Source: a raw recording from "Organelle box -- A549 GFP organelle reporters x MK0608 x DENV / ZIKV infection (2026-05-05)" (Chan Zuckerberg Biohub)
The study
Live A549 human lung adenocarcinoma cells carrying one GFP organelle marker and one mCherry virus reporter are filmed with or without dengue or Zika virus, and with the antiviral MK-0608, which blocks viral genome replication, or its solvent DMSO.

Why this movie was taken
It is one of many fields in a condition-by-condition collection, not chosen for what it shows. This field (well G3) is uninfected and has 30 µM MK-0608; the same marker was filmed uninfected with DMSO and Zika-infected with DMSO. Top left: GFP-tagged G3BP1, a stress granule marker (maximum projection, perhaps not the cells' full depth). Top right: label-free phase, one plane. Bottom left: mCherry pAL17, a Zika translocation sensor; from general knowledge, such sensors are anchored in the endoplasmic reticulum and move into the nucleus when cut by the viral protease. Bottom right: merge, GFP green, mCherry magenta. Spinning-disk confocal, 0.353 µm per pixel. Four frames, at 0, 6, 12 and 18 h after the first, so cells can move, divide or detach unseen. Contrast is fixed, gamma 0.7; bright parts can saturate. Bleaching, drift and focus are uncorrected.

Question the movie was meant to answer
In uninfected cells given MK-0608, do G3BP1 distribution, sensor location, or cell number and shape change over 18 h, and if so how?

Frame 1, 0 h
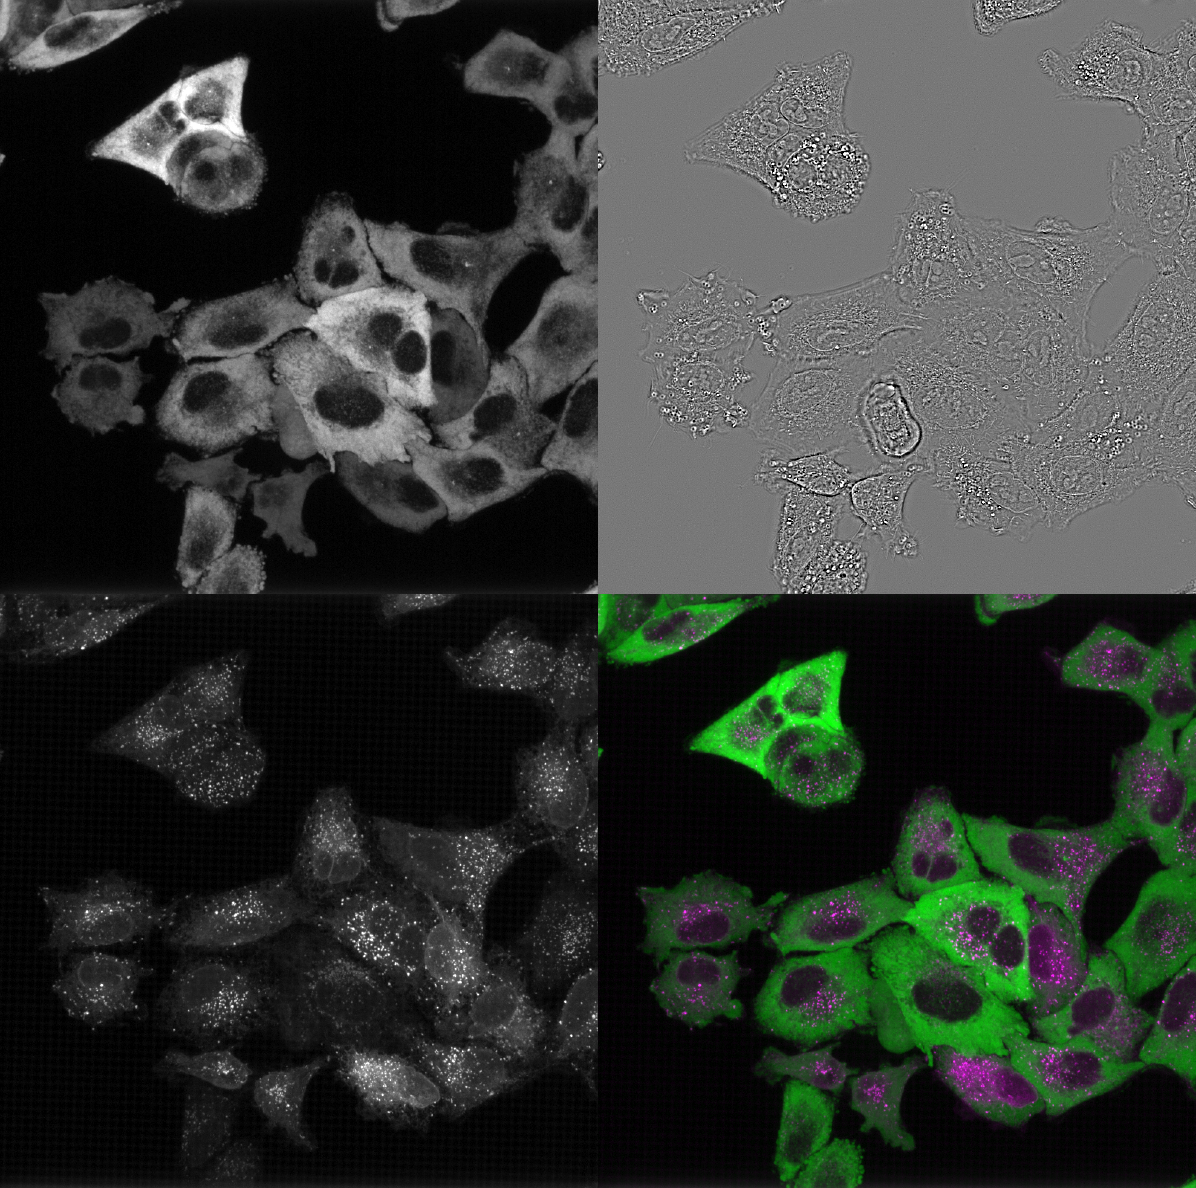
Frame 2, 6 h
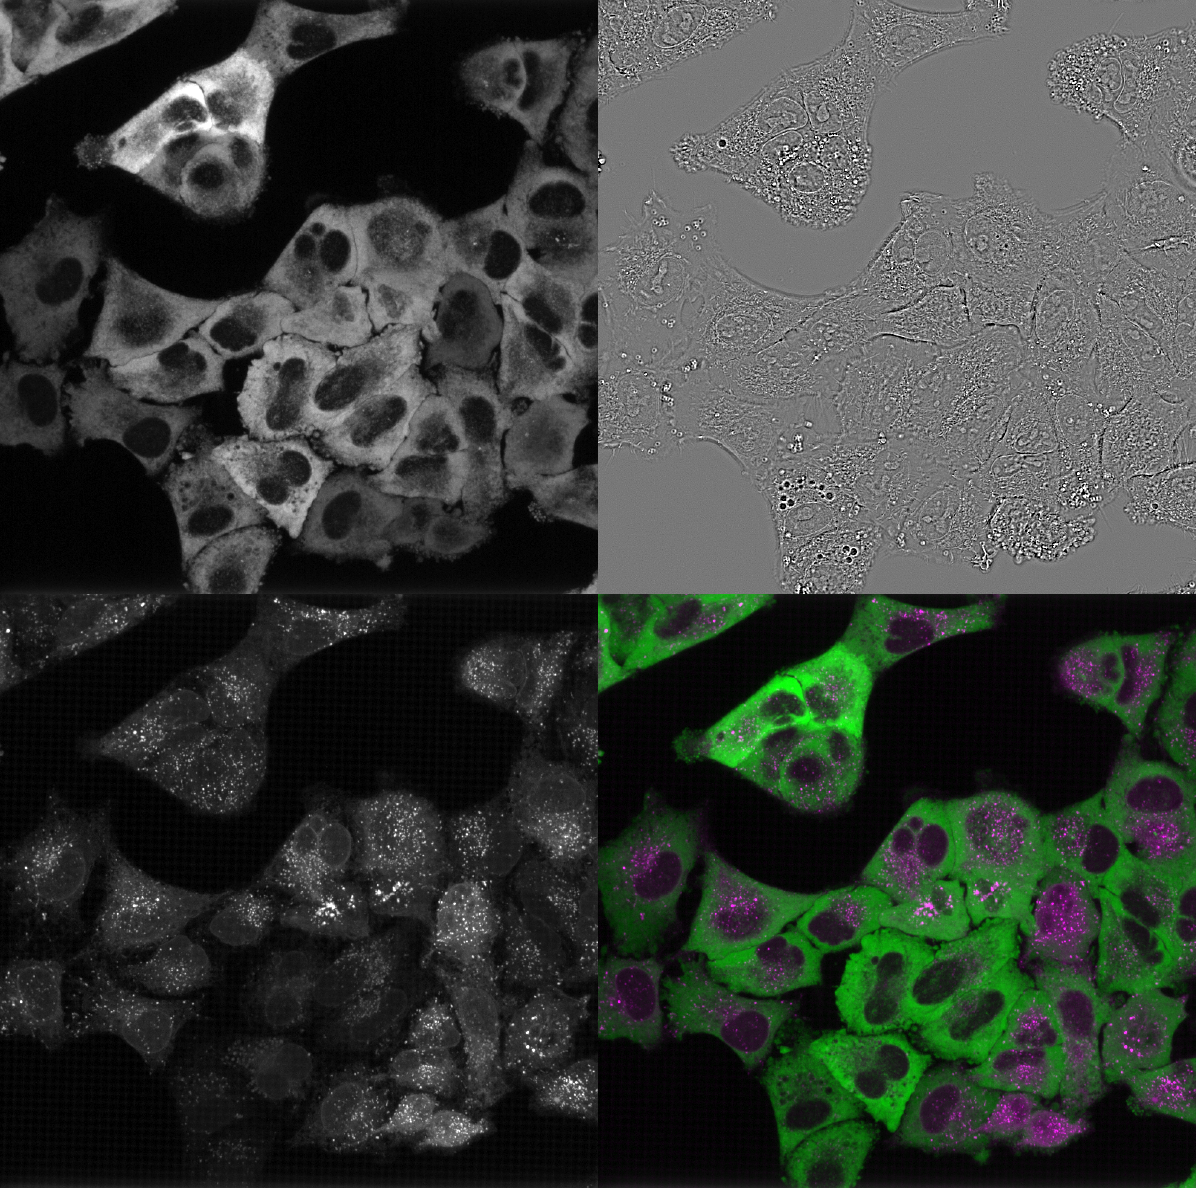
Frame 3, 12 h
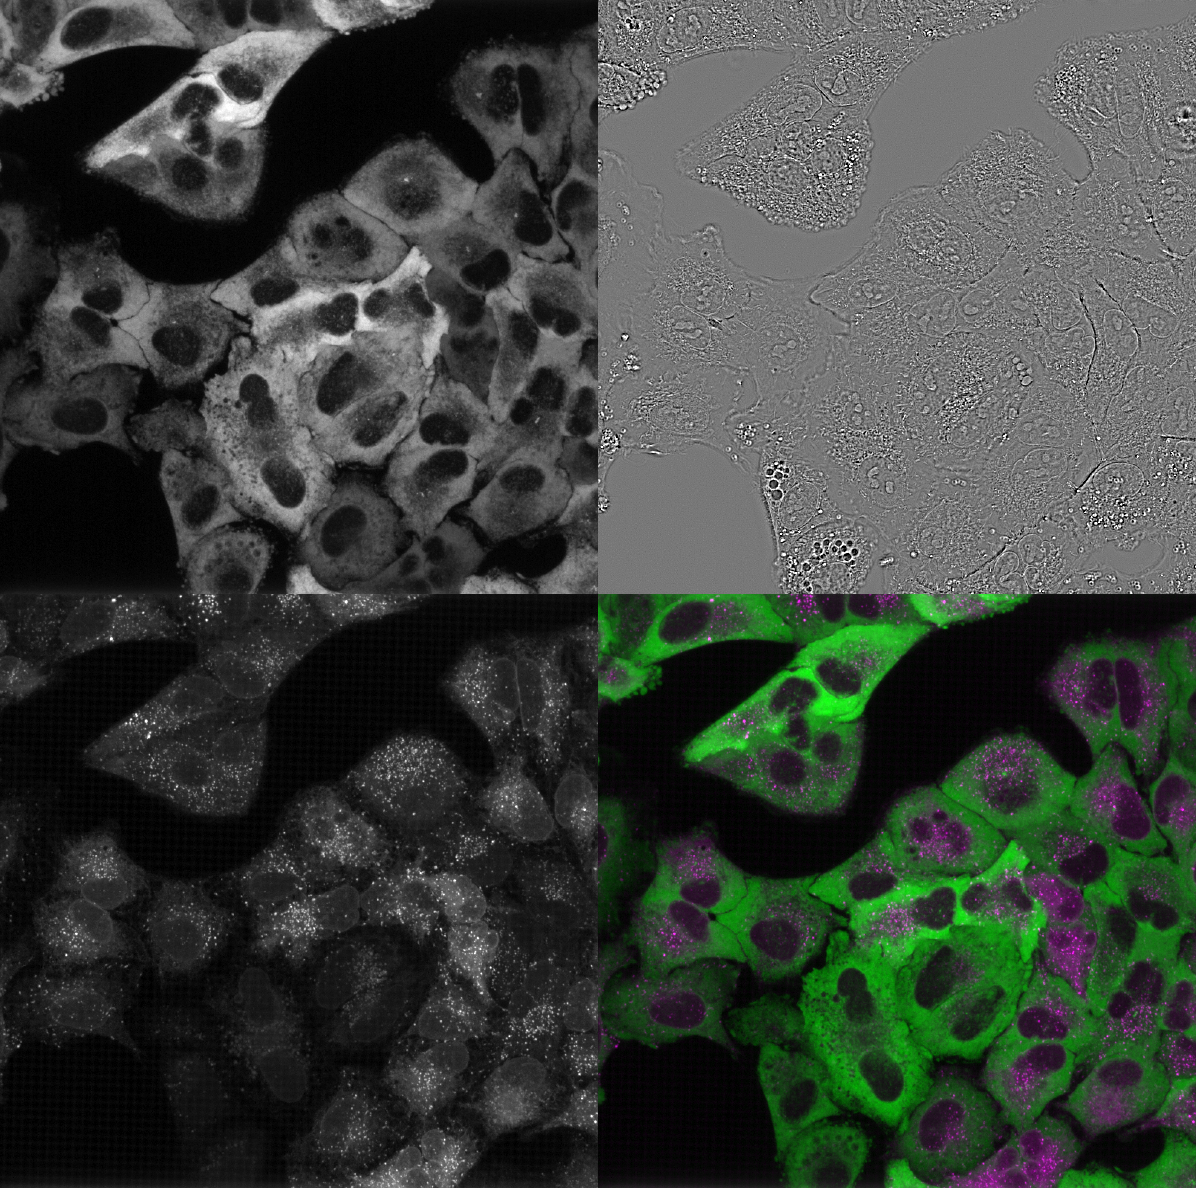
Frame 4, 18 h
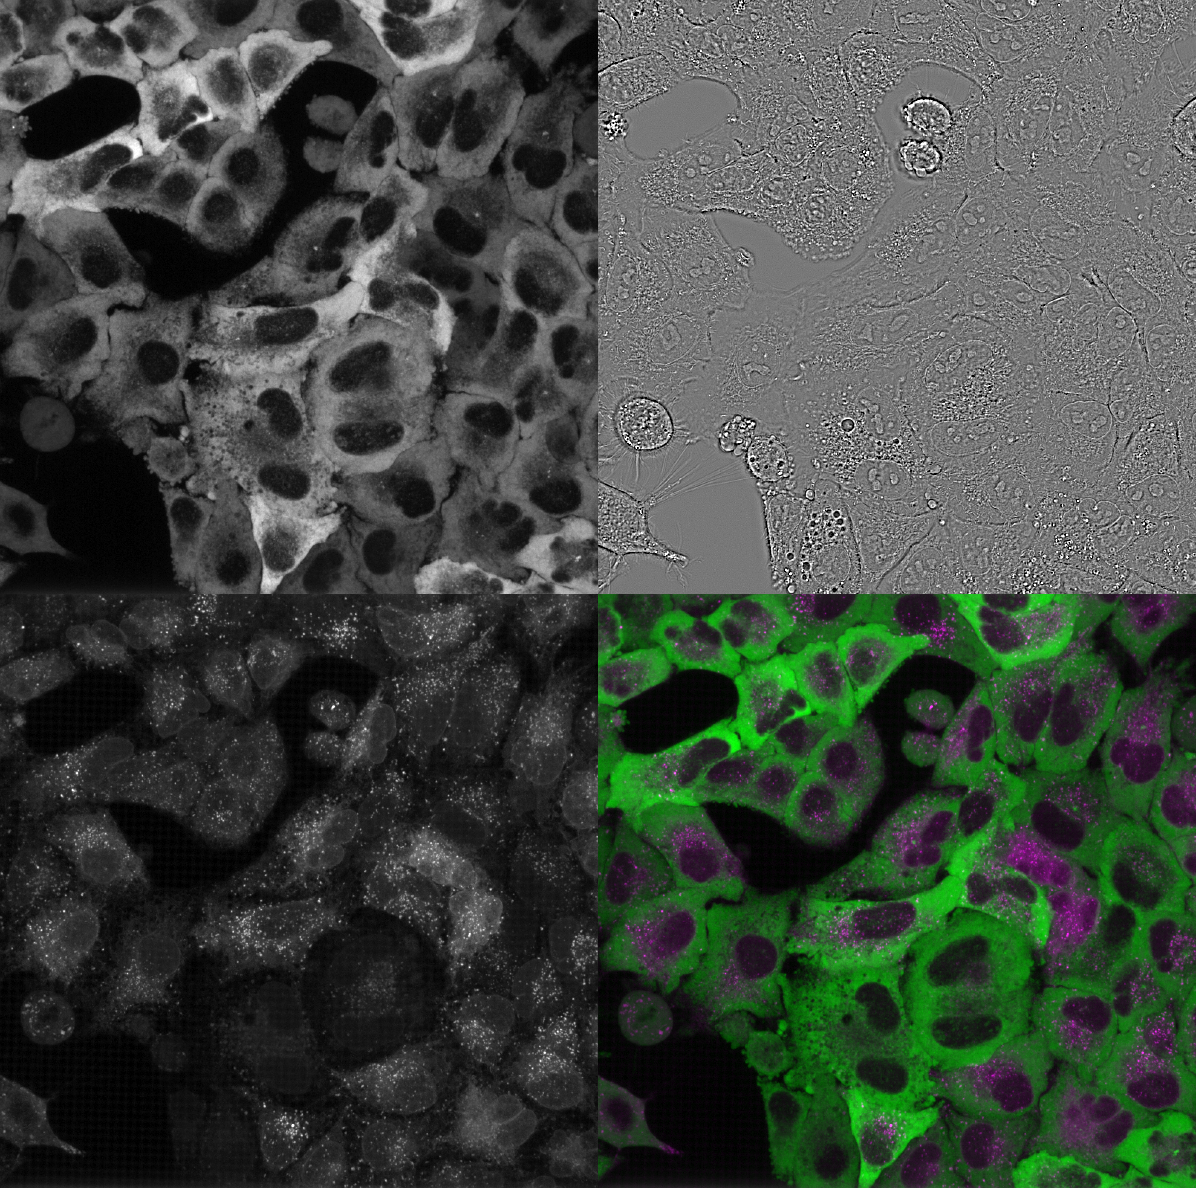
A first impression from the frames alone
Two bordered cells become one vacuolated two-nucleus territory, with the holes extending across both halves. Seen: at 6 h a border separates a bright cell with a dumbbell nucleus from a neighbour that already has small G3BP1-free holes. At 12 and 18 h no border is visible between the two nuclei, and the holes fill the territory around both. Inference: holes starting on one side and later occupying both would fit mixing of cytoplasm, either by cell fusion or by two sisters reopening a late intercellular bridge. A refractile, probably mitotic cell stood near this place at 0 h, which makes sister regression plausible. Independent vacuolation of two overlapping cells would look similar.

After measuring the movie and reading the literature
Two bordered cells become one with two nuclei
In one pair of neighbouring lung cancer cells, a clear dark border seen at 6 h is no longer visible at 12 and 18 h, leaving what looks like one cell with two nuclei; a division that came undone would explain it best, but a hidden border cannot be excluded.

What cannot be tested comes first: there is no membrane marker, bridge marker, z-stack or dense tracking, so neither the loss of membrane nor sisterhood is shown. The count is one pair, in one of three MK-0608 fields and none of three DMSO fields (by eye).

The observation itself stands. At 6 h a dark gap separates an upper cell with a dumbbell nucleus from a lower triangular cell with a two-lobed nucleus. At 12 and 18 h two nuclei share one hole-speckled territory without a visible border in G3BP1 or phase, and granules and dim sensor form one cluster between them. A seam score moves from 0.42 to 0.76 and 0.75 and is stable to jittered placement. Known borders score 0.26-0.76 and interiors 0.63-0.87, so 1 of 11 borders scores as high as the merged zone. The maximum projection could therefore hide a slanted border.

A division that came undone is the best reading, at about 55%. At 0 h an elongated refractile cell, probably in anaphase or early cytokinesis, stood between the later positions with its axis along their line. The two 6 h cells are nearly equal in area (6104 and 6072 px) and G3BP1 content (1783 and 1731), as sisters would be, and the 12 h territory has 16% more area and 12% more G3BP1 than their sum, so both probably stayed (hand outlines). Against this, G3BP1 in the territory falls 22% by 18 h, no bridge is seen at 6 h, and dim sensor is no proof of kinship, because adjacent cells are equally dim.

Overlapping separate cells remain a serious rival at about 32%. Departure of one cell is unlikely: the triangular cell below at 18 h has sensor spots that the 6 h cell lacks. Fusion without a bridge needs more assumptions.

The holes decide little. They are denser in the lower cell at 6 h and later occur in both halves, but their number rises from 24 to 55, so new formation fits as well as mixing.

Nothing ties the event to the drug; multinucleate-looking cells occur in DMSO too. The record reports no such event. The nearest paper opened, PMC4891019, filmed chrysotile-treated RPE-1 daughters that fused after 7 h in cytokinesis, and PMC8699595 reviews furrow regression. What remains is an ordinary, unproven A549 example. The raw stack and the archive's predicted membrane channel are the next check.

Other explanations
(1) Two separate cells, probably sisters, pressed together with an overlapping border that the projection hides (about 32%). For: 1 of 11 known borders scores 0.76, as high as the target, and 5 of 10 interiors score no higher; in field G_3_9 two bright neighbours look nearly joined at 6-12 h yet later appear separate; holes may have formed in both cells independently. Against: interior-like at both 12 and 18 h, one shared organelle cluster, no line in phase.
(2) Fusion without a surviving bridge, sisters or not (about 8%). For: full dark gap at 6 h; sensor level does not prove sisterhood. Against: nearby division at 0 h, near-equal size and G3BP1; no evidence of a fusogen, and no infection.
(3) One cell left and the other became binucleate or was replaced (about 5%). For: a bright triangular cell stands just below at 18 h; 6 h gaps. Against: that cell has bright sensor spots (local 95th percentile 0.44, against 0.09 in the lower 6 h cell); four nuclear bodies are counted in the target and right-hand pair at 6, 12 and 18 h; combined area and G3BP1 are kept to 12 h.
MK-0608 as the cause: untested and not favoured, as multinucleate-looking cells also occur in DMSO.

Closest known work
PMC4891019 (opened in passages): nearest. Time-lapse of chrysotile-treated RPE-1 and LC-HK2 cells: about 20% of mitoses regressed, and one RPE-1 pair, 'after 7 h in cytokinesis', approached and fused into one binucleated cell. Same: two daughters apart for hours, then one binucleate cell. Differs: asbestos fibres, other cell lines, midbody seen, denser filming. Left as new: only an apparent example in A549 cells in a well with MK-0608, with no evidence for the drug.
PMC8699595 (review, opened in passages): furrow regression when the intercellular canal is unstable; abscission delays of several hours.
PMC4910772 (opened in passages): binucleation of MDA-435 cells by trapped nanotubes, filmed every 5 min.
PMC4862633 (opened in passages): MK-0608 (7DMA) against Zika virus; nothing on binucleation in the passages found.
PMC4750701 (opened in passages): toxicity of nucleotide inhibitors through mitochondrial RNA polymerase; nothing on cytokinesis in the passages found.
PMC6702736 and PMC5412395 (search abstracts only): furrow regression in detached cells, and v-Src-induced cytokinesis failure.

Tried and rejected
Brightest-path bottleneck: failed its control. Target ratio 0.52 at 6 h, 0.77 at 12 h, 0.68 and 0.92 at 18 h, but known contacts gave 0.79-0.98 because paths run round through other cells.
First seam score: target 0.48, 0.85, 0.83, but a known border at 18 h scored 0.84; strips ran into nuclei.
Second seam score (jittered): kept, with overlap. Its 90th percentile along the seam is weaker: target 0.87-0.91 at 12 and 18 h, while 4 of 12 borders reach 0.87 or more. Three interior strips in a check lay in the target itself and were dropped in a check.
Line profile: deep dip at 6 h that is later gone, but nuclei clip the strips.
Dim sensor as proof of sisterhood: rejected. Holes as proof of mixing: rejected, because their total rises.
Field G_3_9 pair as a second case: rejected.
Binucleate counts by condition: not attempted, since many nuclei are lobed and there is no DNA dye.

